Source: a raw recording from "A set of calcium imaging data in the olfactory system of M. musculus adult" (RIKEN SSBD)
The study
The authors use in vivo two-photon GCaMP imaging in adult mice at several levels of the olfactory system (sensory neuron cell bodies, their axon terminals in olfactory bulb glomeruli, and mitral/tufted cells) to compare activity during nasal airflow and during odors.

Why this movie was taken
It is one of a series of repeated trials at different airflow rates (50, 200 and 300 are listed for this field), here rate 300 (probably mL/min), field posterior2, trial 2. It films mitral/tufted cell dendrites in glomeruli. GCaMP (variant not recorded) brightens when calcium rises. Both panels show the same 509 x 509 µm field, 1.99 µm per pixel. Left: fluorescence in gray, fixed contrast, lightly smoothed. Right: dF/F against the mean of 0-9 s, 4 µm blur: black no change, red +30%, yellow +80%, white +150% or more, blue -25%, cyan -50%. There are 104 frames, 0.429 s apart, from 0.0 to 44.2 s, as a 3-frame running mean. Airflow times were not recorded; an onset near 13 s is only inferred from other sampled trials, and the offset is unknown. Motion and bleaching are uncorrected, detector offset is not subtracted, and single sniffs cannot be resolved; fast flicker or banding may be aliasing.

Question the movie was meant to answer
Does calcium in mitral/tufted dendrites change during nasal airflow at this rate, and if so when, where and in which direction?

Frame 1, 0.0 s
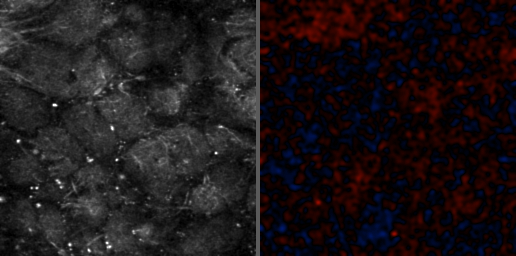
The mitral and tufted cells, the output neurons of the olfactory bulb, are close to their resting level of activity. Their GCaMP-filled apical tufts show as roughly rounded, faintly fluorescent glomeruli packed side by side. Brighter fibres within and between them are probably dendrite shafts, and the dark gaps probably hold unlabelled periglomerular cells and vessels. The small bright dots could be dendrites cut end-on or autofluorescent deposits.

In other work, each glomerulus gathers axons from sensory neurons expressing one odorant receptor. Those axons release glutamate onto the tufts, directly and through external tufted cells, while periglomerular and short-axon cells inhibit them. Many sensory neurons also respond to the mechanical force of air, so airflow alone could raise dendritic calcium in some glomeruli and, through lateral inhibition, lower it in others. This trial tests that at a high flow rate.

Calcium now differs little from the 0–9 s mean, which includes this frame: weak rises and dips are mingled across the field, mostly without glomerular outlines. A group of glomeruli at one edge sits slightly higher, and a few patches slightly lower. These could be spontaneous or breathing-linked activity, but slow drift or bleaching could also explain them. Cells with steady tonic firing would look the same as silent ones here.

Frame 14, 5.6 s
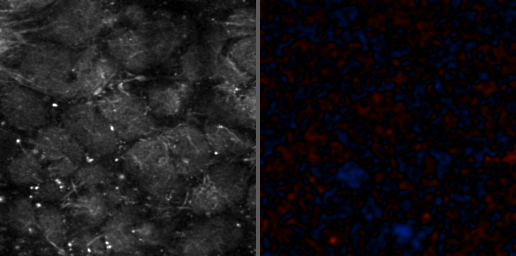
Individual glomeruli now show weak, independent calcium fluctuations while the field as a whole stays at baseline, before the inferred airflow onset. The tufts of one small glomerulus near the lower edge rose by about 10% for roughly three seconds, peaking around 1.7–2.6 s, and have now dropped slightly below their mean. A glomerulus nearer the left side did the reverse, dipping until about 2.6 s and then staying marginally above its mean. Another, between them, is now dipping.

Because these changes fill whole glomeruli at different times, shared input to each tuft group is more likely than tissue-wide movement. Probably external tufted bursts or breathing-driven sensory input raise calcium together in sister dendrites. The dips could be local inhibition or just pauses in ongoing activity, and aliased breathing could set the apparent tempo.

The edge elevation at 0.0 s faded within about a second, too fast for the bleaching I suggested; a brief movement or start-up effect remains possible.

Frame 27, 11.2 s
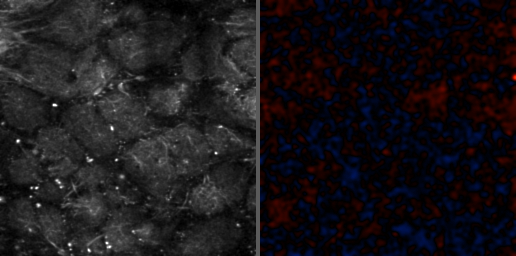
Mitral and tufted tufts keep fluctuating glomerulus by glomerulus, with no field-wide response yet before the inferred airflow onset. The small glomerulus near the lower edge stays below its mean until at least 7.3 s, recovers by 8.6 s and is weakly low again now. Its early peak raised its own mean and exaggerates the dip, but the recovery suggests that ongoing activity paused and resumed, through inhibition or a lull in excitatory drive.

Other tufts change more briefly. A glomerulus right of centre dips at 6.4 s and is slightly raised now, tissue along the upper edge dips at 7.3 s and then partly rises at 8.6 s, and several glomeruli on the lower left rise weakly at 9.4–10.3 s. This changing pattern fits separate local inputs, probably spontaneous or breathing-linked. The present faint rises in the upper field are broader and less glomerular, so slight movement or drift could contribute; they are not yet evidence of an airflow response.

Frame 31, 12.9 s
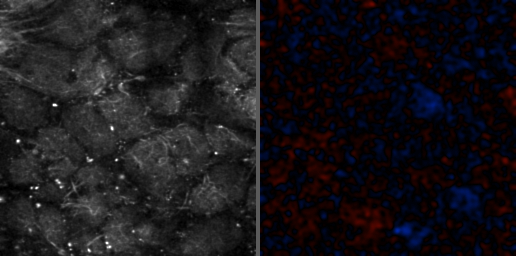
Calcium is now falling in the tufts of a few glomeruli while it rises weakly in others. The glomerulus right of centre stays slightly raised until 11.6 s, drops below its mean by 12.0 s and lower by 12.4 s, then holds. A lower-right glomerulus is clearly down from 12.4 s, and the small one near the lower edge stays low and deepens. Just beside that one, tufts rise weakly from about 12.4 s.

Neighbours moving in opposite directions, with dips that fill whole glomeruli, argue against focus drift. Sister dendrites probably lost shared excitation or received more inhibition from periglomerular or short-axon cells. For calcium to fall below the mean, these tufts must have had ongoing activity to lose, and the decline is limited by calcium clearance and GCaMP decay.

The dips begin before the inferred onset, but that time is uncertain, so they could be early airflow suppression or further spontaneous fluctuation. The broad upper-field rise has faded, so it was not a sustained response.

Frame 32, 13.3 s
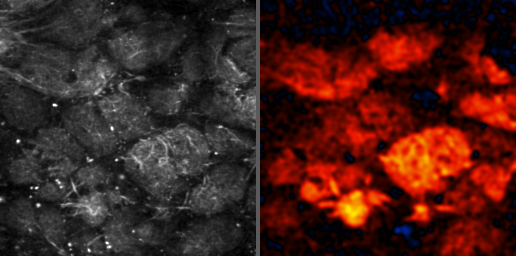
Mitral and tufted cells across much of the field have abruptly switched on together, the first field-wide response and close to the inferred airflow onset. Within one frame, calcium rises by roughly half in the large central glomerular area and more in a small lower-left glomerulus, with weaker rises toward the upper left, upper centre and right edge. Fibres in the active tufts brighten in place, as do processes radiating from the small glomerulus, so dendritic calcium rather than movement explains the change.

Sensory axons excited by airflow, mechanically or by trace odour, probably release glutamate, and external tufted cells may amplify it; depolarisation and spikes would then admit calcium. A deep sniff could look the same in one trial, but five other trials of this field, three of them at this rate, begin to rise at the same time, which favours a timed stimulus. Frame averaging blurs the exact onset and speed.

The response is selective: the glomerulus right of centre and the small lower-edge one remain partly below their means, consistent with weak drive or inhibition. The lower-right dip has reversed to a weak rise, so it was not sustained suppression.

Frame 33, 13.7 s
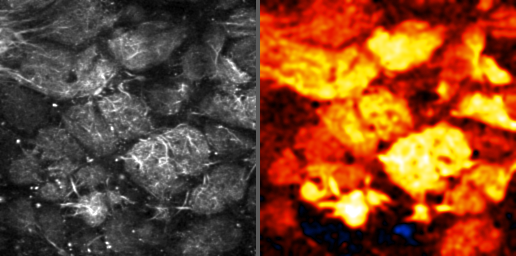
Mitral and tufted dendrites are still gaining calcium, and more glomeruli have joined the response. Calcium has roughly doubled in the large central area and upper-central glomerulus, while the small lower-left glomerulus is near +140%. The adjoining pair left of centre climbs from about +15% to +60–75%. Frame averaging stretches any sudden onset, but it should stretch all glomeruli alike. The pair and the upper-left and upper-central tufts multiply their first step three- to fourfold, against about twofold in the central and lower-left tufts, so they were probably recruited slightly later, perhaps through weaker sensory input or slower external tufted amplification. Upper-edge tissue also moves from slightly below its mean to as much as +35–40%.

Selectivity persists: a glomerulus at the left stays near baseline beside strongly active neighbours, probably because its receptor type is poorly driven. The dip right of centre has gone, so it was transient too. The small lower-edge glomerulus remains low, at about −11%, and a glomerulus to its left, below the strongest responder, now dips very weakly. Lateral inhibition through periglomerular or short-axon cells could explain this, but lost excitation remains possible.

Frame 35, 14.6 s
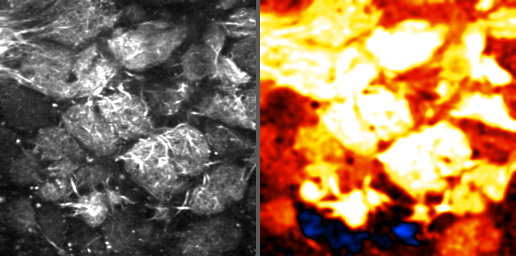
Mitral and tufted dendrites are still accumulating calcium, and the later-recruited glomeruli are catching up. The pair left of centre passes from +60–75% at 13.7 s to about +145%, and upper glomeruli and those on the right edge reach a similar level. Averaging alone would have finished smearing a sudden step by about 14.2 s, so the further rise points to continuing sensory input or external tufted bursting, with GCaMP's slow rise also contributing.

Not all tufts follow. The early strong responder at lower left has little visible further rise, though the scale is saturated there. A small glomerulus just above it has already turned: it peaked near +60% at 14.2 s and is down to about +36%, faster than most, as if its drive adapts or inhibition builds. The left glomerulus stays only weakly raised.

Suppression deepens alongside excitation: the small lower-edge glomerulus falls to about −20%, and the glomerulus beneath the strong responder to about −10%. The parallel timing fits lateral inhibition of ongoing activity, but loss of sensory drive would look the same. In odour responses, calcium suppression in mitral/tufted dendrites nearly always came with reduced glutamate input (PMC8059884). The weak rise between glomeruli could be scattered light.

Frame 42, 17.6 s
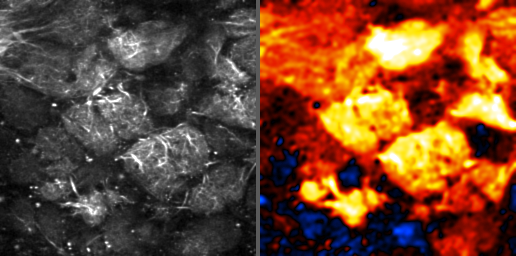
Mitral and tufted tufts have passed their peak, and the response is splitting into transient and sustained glomeruli. Calcium levels off around 15.0 s, falls fastest from 15.4 to 16.3 s, then more slowly. The upper-left group drops from above +100% to roughly +35–45%, while the upper-central tufts stay near +140% and the right-edge ones near +115%. The pair left of centre and the large central area settle in between; the pair's right member starts to fall about half a second before its left. An outer far lower-left glomerulus gives only a brief response, near +40% until 15.4 s and almost back to its mean by 17.6 s. GCaMP decay alone should bring all of them down similarly, so the sustained tufts probably still receive input. Elsewhere sensory adaptation, presynaptic inhibition of axon terminals or periglomerular inhibition may cut the drive.

Some glomeruli reverse from excitation to suppression: the small one above the lower-left responder goes from its peak near +60% at 14.2 s to about zero by 15.9 s and −10% by 17.6 s, and a patch at the left follows. Lateral inhibition outlasting excitation would do this, and so would a fall in sensory input below its resting level. Their local, staggered timing argues against bleaching.

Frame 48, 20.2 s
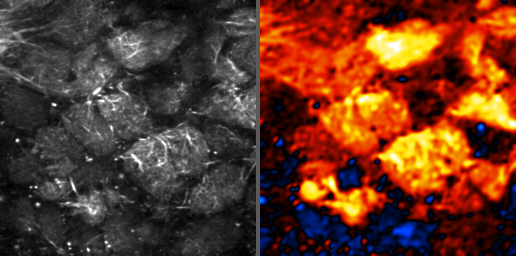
Mitral and tufted tufts do not simply decay: many gain calcium again and then lose it within about a second of each other. The lower-left responder climbs from about +87% at 18.0 s to +126% at 19.3 s and falls back to +88% by 20.2 s. The left half of the central area rises from about +89% to +103% at 18.9 s, then drops to +74%. The lower-right glomerulus swells and sinks in the same way. Upper-central tufts stay near saturation until 18.9 s and fall to about +113%, and right-edge tufts drop to about +86%.

The pair left of centre lacks the swell. Its two members fall together between 18.4 and 19.7 s, to about +50%, and then level off, while the central area holds half a second to a second longer.

Passive GCaMP decay cannot produce a second rise, so sensory or external tufted drive must have increased again. A shared rhythm such as breathing, aliased by the slow scan, could supply it, with adaptation or inhibition in each glomerulus setting the lag.

Suppression persists in the small lower-edge glomerulus (about −23%) and the one beneath the lower-left responder (about −10%).

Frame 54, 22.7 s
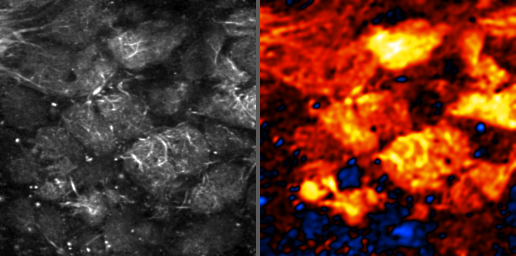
Mitral and tufted tufts go through another shared swell and then begin to lose calcium together. From a trough near 19.7–20.6 s, upper-central tufts rise from about +113% to +130% at 21.9 s, the lower-left responder from +78% to +91%, the left member of the pair from about +50% to +70% and the left half of the central area from +70% to +80%. Renewed gains show that drive had not ended by then; their common tempo again suggests breathing or fluctuating airflow.

By 22.7 s most have turned down: upper-central to about +110%, the left central half to +66% and the lower-left responder to +69%. The right central half leads, from about +70% at 21.4 s to +44%, and the pair's right member also falls further in proportion than its left. The central area may therefore hold two glomeruli with separate inputs, or one with unevenly driven tufts, with adaptation or periglomerular inhibition setting the difference.

A few tufts do not fall. Right-edge tufts hold near +75–80%, the small round glomerulus beside the lower-left responder stays near +93%, and the extreme right-edge tuft gains calcium from about +32% to +62%.

The small lower-edge glomerulus and the one beneath the lower-left responder remain suppressed.

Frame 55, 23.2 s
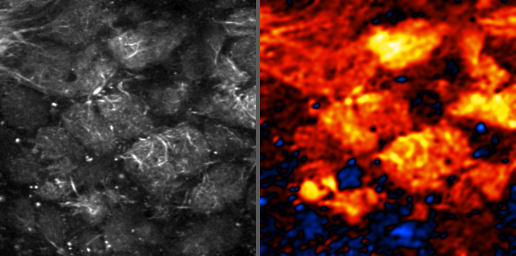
Mitral and tufted tufts continue the common loss of calcium that set in after the last swell. Upper-central tufts fall from about +110% to +98%, right-edge tufts from +76% to +63%, the left half of the central area from +66% to +55% and the lower-left responder from +69% to +53%. The small round glomerulus beside that responder, which had held near +93%, now drops to about +81%, and the extreme right-edge tuft stops rising. The pair left of centre, already lower, barely changes.

Tufts that had been holding now join those already falling, which suggests a common cause such as weaker airflow drive or a pause between breaths, more than separate adaptation in each glomerulus. Most have now lost calcium for two or three frames, so this is more than a one-frame fluctuation, although the earlier swells were also followed by shared falls.

The weakly driven glomeruli right of centre and below the right-edge group stay within a few percent of their means. The suppressed lower-edge glomerulus shows no rebound, so its ongoing activity has not visibly resumed.

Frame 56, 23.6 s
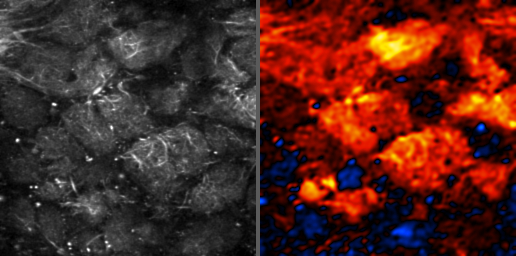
Mitral and tufted tufts are losing calcium together, and faster. Upper-central tufts fall to about +77%, right-edge tufts to +45% and the left half of the central area to +38%, and the lower-right glomerulus comes close to its mean. Both members of the pair left of centre and the right central half drop in the same frame. The lower-left responder falls to about +35%, and the small round glomerulus beside it, which had held best, to about +59%.

This common timing favours loss of a shared drive, probably airflow ending or weakening, with calcium clearance and GCaMP decay shaping the fall. A pause in breathing could look the same in one trial, but the field falls at the same time in the other three trials at this rate, so a timed end of the stimulus is more likely.

A patch low on the left side and the glomerulus above the lower-left responder dip slightly further, while the weakly driven left glomerulus edges upward to about +9%. Inhibition may be outlasting excitation, sensory input may have dropped below its resting level, or fading scattered light may be unmasking earlier suppression. The lower-edge glomerulus still shows no rebound.

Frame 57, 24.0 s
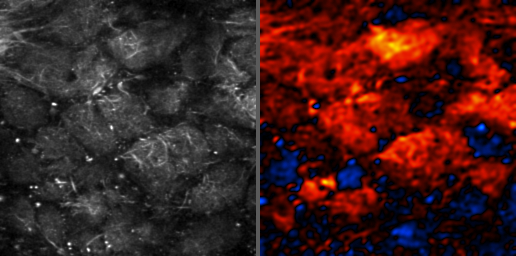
Mitral and tufted tufts keep losing calcium together. Upper-central tufts drop from about +77% to +53%, right-edge tufts from +45% to +27%, the left half of the central area from +38% to +23% and the pair left of centre to about +25% and +15%. Tufts that held up differently for seconds now each lose about a third to two fifths of their remaining signal in one frame, as expected if sensory drive stops and calcium clearance plus GCaMP decay set the pace. Airflow ending is the likeliest cause, since repeats of this trial fall at the same moment.

Suppression becomes more visible as excitation fades: tissue below the right-edge group now dips across a glomerulus-sized area, the patch low on the left side deepens to about −9%, and the lower-right glomerulus falls just below its mean. Periglomerular or short-axon inhibition may outlast the drive, but fading scattered light could also unmask older dips.

Other tufts have turned upward. The left glomerulus reaches about +12% and the outer far lower-left one about +14%, and the inner one beside it has climbed from about −9% to its mean. These could be new excitation or release from inhibition.

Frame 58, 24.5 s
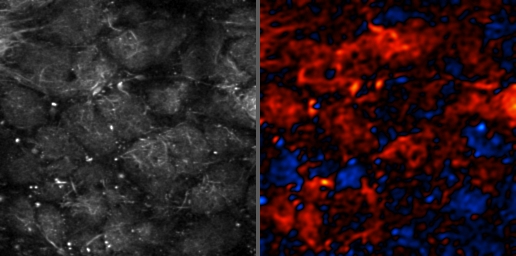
Mitral and tufted tufts are diverging again: most responders keep losing calcium while other glomeruli gain it. Upper-central tufts fall to about +24%, both halves of the central area to below +10%, and the pair left of centre to about +12% and zero, a continued shared decline that fits lost sensory drive.

Two neighbouring far lower-left glomeruli and one at the left edge now reach about +17–19%, their tufts brightening as whole units. Their histories differ. The inner lower-left one is the tissue that lay about 10% below its mean beneath the strong responder throughout the response, whereas the outer one had answered the onset briefly and the left-edge one weakly. Fading scattered light cannot explain a gain, so these cells probably receive new excitation, are released from inhibition, or rebound through external tufted bursting. A tuft at the extreme right edge, already active before the decline, also brightens again.

The small lower-edge glomerulus, suppressed near −22% since the peak, recovers to about −10%, and tufts beside it rise to about +10%. The lower-right glomerulus sinks further. Inhibition or lost drive is therefore shifting locally, not lifting everywhere.

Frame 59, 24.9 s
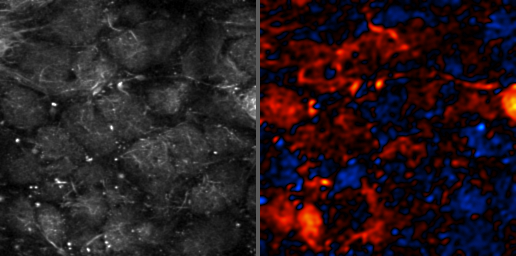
Mitral and tufted cells are moving into an off-phase: the glomeruli that answered airflow most strongly are nearly back to rest while others gain calcium. Upper-central tufts sink to about +14% and the central area to about +4%, more slowly than before, as expected when calcium clearance nears baseline. The right member of the pair left of centre, which led both the first and the last declines, now dips about 5% below its mean, so ongoing inhibition or lost tonic drive probably adds to simple decay there.

The late risers continue. The inner of the two far lower-left glomeruli reaches about +40%, its neighbour and the left-edge one just over +20%, tufts beside the small lower-edge glomerulus about +18%, and the extreme right-edge tuft about +60%. The lower-edge glomerulus itself is almost back to its mean. Neurons around glomeruli can respond selectively to the end of an odour (PMC3578271), so an off-response is plausible here; rebound after inhibition, a new breath or lingering odour could also explain it. Suppression persists at lower right and below the right-edge group, so release from inhibition, if it is the cause, remains local.

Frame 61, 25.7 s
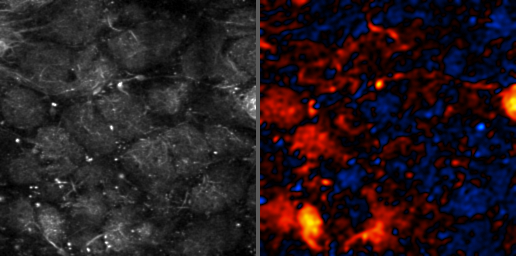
The off-phase is recruiting more mitral and tufted tufts, while the airflow responders finish returning to rest. The inner far lower-left glomerulus climbs from about +40% to +65%, mostly by 25.3 s and more slowly afterwards. A glomerulus just outside the pair left of centre, weakly active through the response, had dipped to about +2% and now recovers in steps to about +24%. Tufts near the lower edge reach about +35%. Beside them the small lower-edge glomerulus crosses its mean to about +5%, so the most strongly suppressed tufts of the response are now slightly excited. This gain has lasted longer than frame averaging could stretch a single step, so excitation is probably continuing, through rebound external tufted bursting, release from inhibition, or a new breath or lingering odour.

Upper-central tufts sink to about +8% and central ones to their mean, while weak dips spread on the right side. Near the left edge, a suppressed patch beside the new riser recovers to its mean, fitting local release. The glomerulus above the lower-left responder stays about 10% low, so release is not general. The extreme right-edge tuft levels off near +74% and the left-edge glomerulus near +20%.

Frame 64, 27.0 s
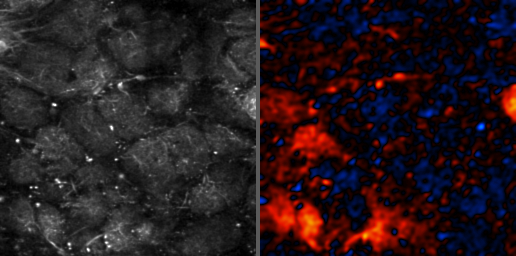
The off-phase has stopped growing as a whole, and its mitral and tufted tufts are now following separate time courses. The inner far lower-left glomerulus, the largest glomerulus-wide late riser, holds near +64% until 26.2 s, then falls to about +46%. The extreme right-edge tuft drops from about +74% to +50%, and the left-edge glomerulus also eases. Meanwhile the outer far lower-left glomerulus edges up to about +30%, tufts near the lower edge stay near +35–38% and those just outside the pair left of centre near +25%. The small lower-edge glomerulus keeps climbing, to about +16%, well above where it began.

Neighbours moving in opposite directions argue against one shared late input that is now simply ending. Each glomerulus probably sets its own duration through external tufted bursting, local inhibition or lingering receptor drive; GCaMP decay alone would not hold the steady ones up.

The earlier responders rest near baseline. Dips at lower right become patchier and shallower, consistent with inhibition lifting or tonic activity resuming. The dip above the lower-left responder is also shrinking, to about −7%, so recovery is spreading although uneven.

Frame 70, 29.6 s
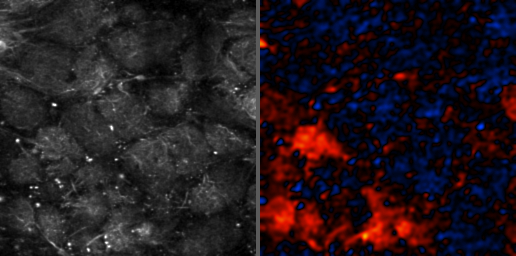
The off-phase is fading tuft by tuft rather than switching off. The inner far lower-left glomerulus sinks from about +46% to +21%, while its outer neighbour peaks near +36% at 27.9 s, overtakes it, and then eases to about +30%. The extreme right-edge tuft falls to about +18% and the left-edge glomerulus to about +7%. These losses are slower than the airflow responders' fall around 23–24 s, so excitation is probably tapering rather than stopping, with GCaMP decay following it.

Other tufts are still driven. The glomerulus just outside the pair left of centre stays near +30%, and the lower-edge group peaks around +42% at 27.9 s before easing to +30%. On its right side the small glomerulus that was suppressed by about 22% throughout the response is now raised by about 25–30%. Its reversal has built up steadily since 24 s, so a single rebound burst is unlikely; release from inhibition with lingering receptor drive or external tufted activity fits better.

The dip above the lower-left responder has almost gone. Faint dips spread across the upper field without glomerular outlines, so slight bleaching or the tissue's small displacement since the response could explain them.

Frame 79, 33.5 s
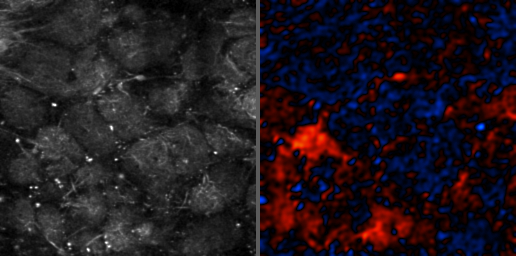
The off-phase keeps draining out of the mitral and tufted tufts, but one glomerulus stays active. The outer far lower-left glomerulus falls from about +30% to +15%, most clearly after 31.3 s, and its inner neighbour sinks to about +14%. The lower-edge group drops to roughly +18% by 32.6 s. The small glomerulus on its right side, which had swung from suppression to about +30% at 30.5 s, loses most of that gain by 32.2 s. The slower losses fit tapering input more than calcium clearance alone.

The glomerulus just outside the pair left of centre eases from about +30% to +19% at 32.2 s, then returns to +28% by 33.5 s. It has now stayed raised for about eight seconds, so its tufts probably still receive external tufted or lingering receptor drive. The lower-edge group, its small neighbour and right-edge tissue also rise slightly at 33.5 s, perhaps from a fresh breath. The tissue does not visibly move at this moment, so these small gains are probably real calcium changes.

The glomerulus above the lower-left responder has returned to just above its mean, so the suppression there has ended.

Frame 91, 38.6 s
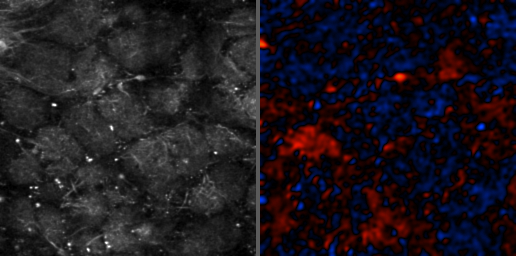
Most mitral and tufted tufts are settling back towards rest, but individual glomeruli still flare separately. The outer far lower-left glomerulus, which had decayed to about +15%, climbs again to about +25% by 36.0 s, holds until 36.9 s, then drops to about +8%. Decay alone cannot produce this second rise, so these tufts probably received a fresh breath-linked or external tufted burst.

The glomerulus just outside the pair left of centre eases to about +12–15%, partly recovers to +20% at 37.8 s and slips again, suggesting intermittent drive riding on a slow decline. The lower-edge group does much the same, and the extreme right-edge tuft loses its small late rise after 35.2 s. The small lower-edge glomerulus stays slightly above its mean.

A glomerulus between the upper-central and right-edge groups instead gains calcium gradually, to about +10% at 37.8–38.6 s. These staggered timings resemble the independent fluctuations before airflow, though lingering receptor input remains possible. The former dips at lower left and lower right are now within a few percent of their means, so little suppression is left to see.

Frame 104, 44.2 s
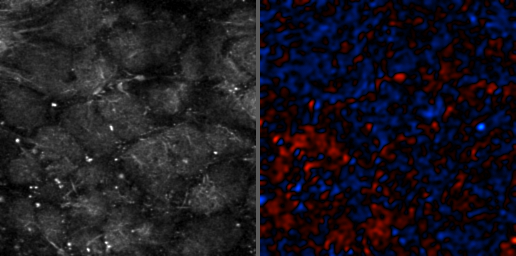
Mitral and tufted tufts are close to rest, with the last late activity ebbing glomerulus by glomerulus. The one just outside the pair left of centre holds near +16% until about 40.3 s, then slips to roughly +6–8% by 43.3 s, so the drive that sustained it for over 15 seconds is probably waning.

Brief separate flares continue: the extreme right-edge tuft rises to about +16% at 40.3 s and fades by 42.5 s, while the glomerulus between the right-edge and upper-central groups loses its slow gain after 40.3 s. The lower-edge group falls nearly to baseline by 42.0–42.5 s, then returns to about +10%, perhaps with breath-linked or external tufted input. The small lower-edge glomerulus ends a few percent below its mean, within its range before airflow. The lower-right glomerulus is back at its mean, consistent with recovered tonic activity. Weak upper-field dips lack glomerular outlines, so bleaching or a standing tissue displacement of about 1 µm may explain them.

Overall, this trial supports selective excitation during probable airflow, local suppression that reverses afterwards, and a distinct off-phase. Repeats at this rate show the same onset and fall, so the sequence is tied to a timed stimulus, although the airflow times themselves are missing.

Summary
Mitral and tufted cells receive sensory input in glomerular dendritic tufts, where local interneurons and external tufted cells shape it. Before 12 s, single glomeruli fluctuated independently around baseline, and a few dipped at 12.0–12.9 s. At 13.3 s many tufts gained calcium together. Several passed +100% by 13.7–14.6 s, while a few glomeruli stayed flat or fell below their means.

From 15.4 s the responders diverged. The upper-left group decayed quickly and an outer far lower-left glomerulus almost completely, whereas upper-central tufts stayed above +100% until about 23 s. Smaller shared swells near 19 and 21–22 s rode on the plateau, as breathing might produce. From about 22.5 s the responders declined together, which suggests that a shared drive ended.

From 24.0–24.5 s other glomeruli rose, led by an inner far lower-left one that averaged about +65% near 25.7 s. The small lower-edge glomerulus swung from about −22% to nearly +30% by 30 s. These tufts faded unevenly, and one stayed raised for over 15 s. By 44.2 s most tufts were near rest.

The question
Yes, with one caution. Dendritic calcium changes in both directions. It rises from 13.3 s in the central, upper, right-edge and lower-left glomeruli (13.7 s frame), remains raised in many until about 22.5 s, and then falls (24.0 s frame). It drops below the mean in the small lower-edge glomerulus and in the one beneath the lower-left responder (14.6 and 23.2 s); both later rise above it (25.7 and 29.6 s). The other three trials at this rate repeat the onset, the fall and both reversals at nearly the same times, so a timed stimulus, probably airflow from about 13 to 23 s, is much likelier than chance sniffs. Airflow times are not recorded, breathing is unresolved, and trace odour is possible. In the one trial at rate 50 that was compared, the same tufts peak similarly but are mostly near baseline by 20 s, which hints that high flow sustains the response; one trial cannot establish it.

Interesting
1. The inner far lower-left glomerulus and the small lower-edge one lie below their means during the response and above them afterwards, in every trial at this rate. This could be rebound after lateral inhibition, or sensory input that is itself suppressed and then returns; in odour responses, suppressed mitral/tufted calcium usually tracks suppressed glutamate (PMC8059884). Off-responses are known in neurons around glomeruli (PMC3578271). I am confident of the sequence, not the cause. Imaging sensory terminals simultaneously, or blocking GABA receptors locally, would separate these. The late risers are not one separate set: the extreme right-edge tuft and the outer lower-left glomerulus also rose during the response.

2. The right half of the central area declines before the left from about 21.4 s, and the right member of the adjoining pair falls first after the peak, although the pair falls together near 19 s. Adaptation or inhibition may be set per glomerulus, or within one. I am moderately sure of the stagger; mapped glomerular borders and terminal imaging would test it.

3. Above that pair, a hooked process brightens again from 24.5 to 27 s while nearby tufts are near rest, and a swelling beside it rises from about 25 s and stays up to the end. Both recur in the other trials at this rate, and both survive correction for the tissue's sideways shift of up to 1.8 µm. The hook is probably a real late burst, perhaps in an external tufted cell. I am less sure of the swelling, because the shift also recurs and a focus change could accompany it. Volume imaging with sparse labelling would tell.

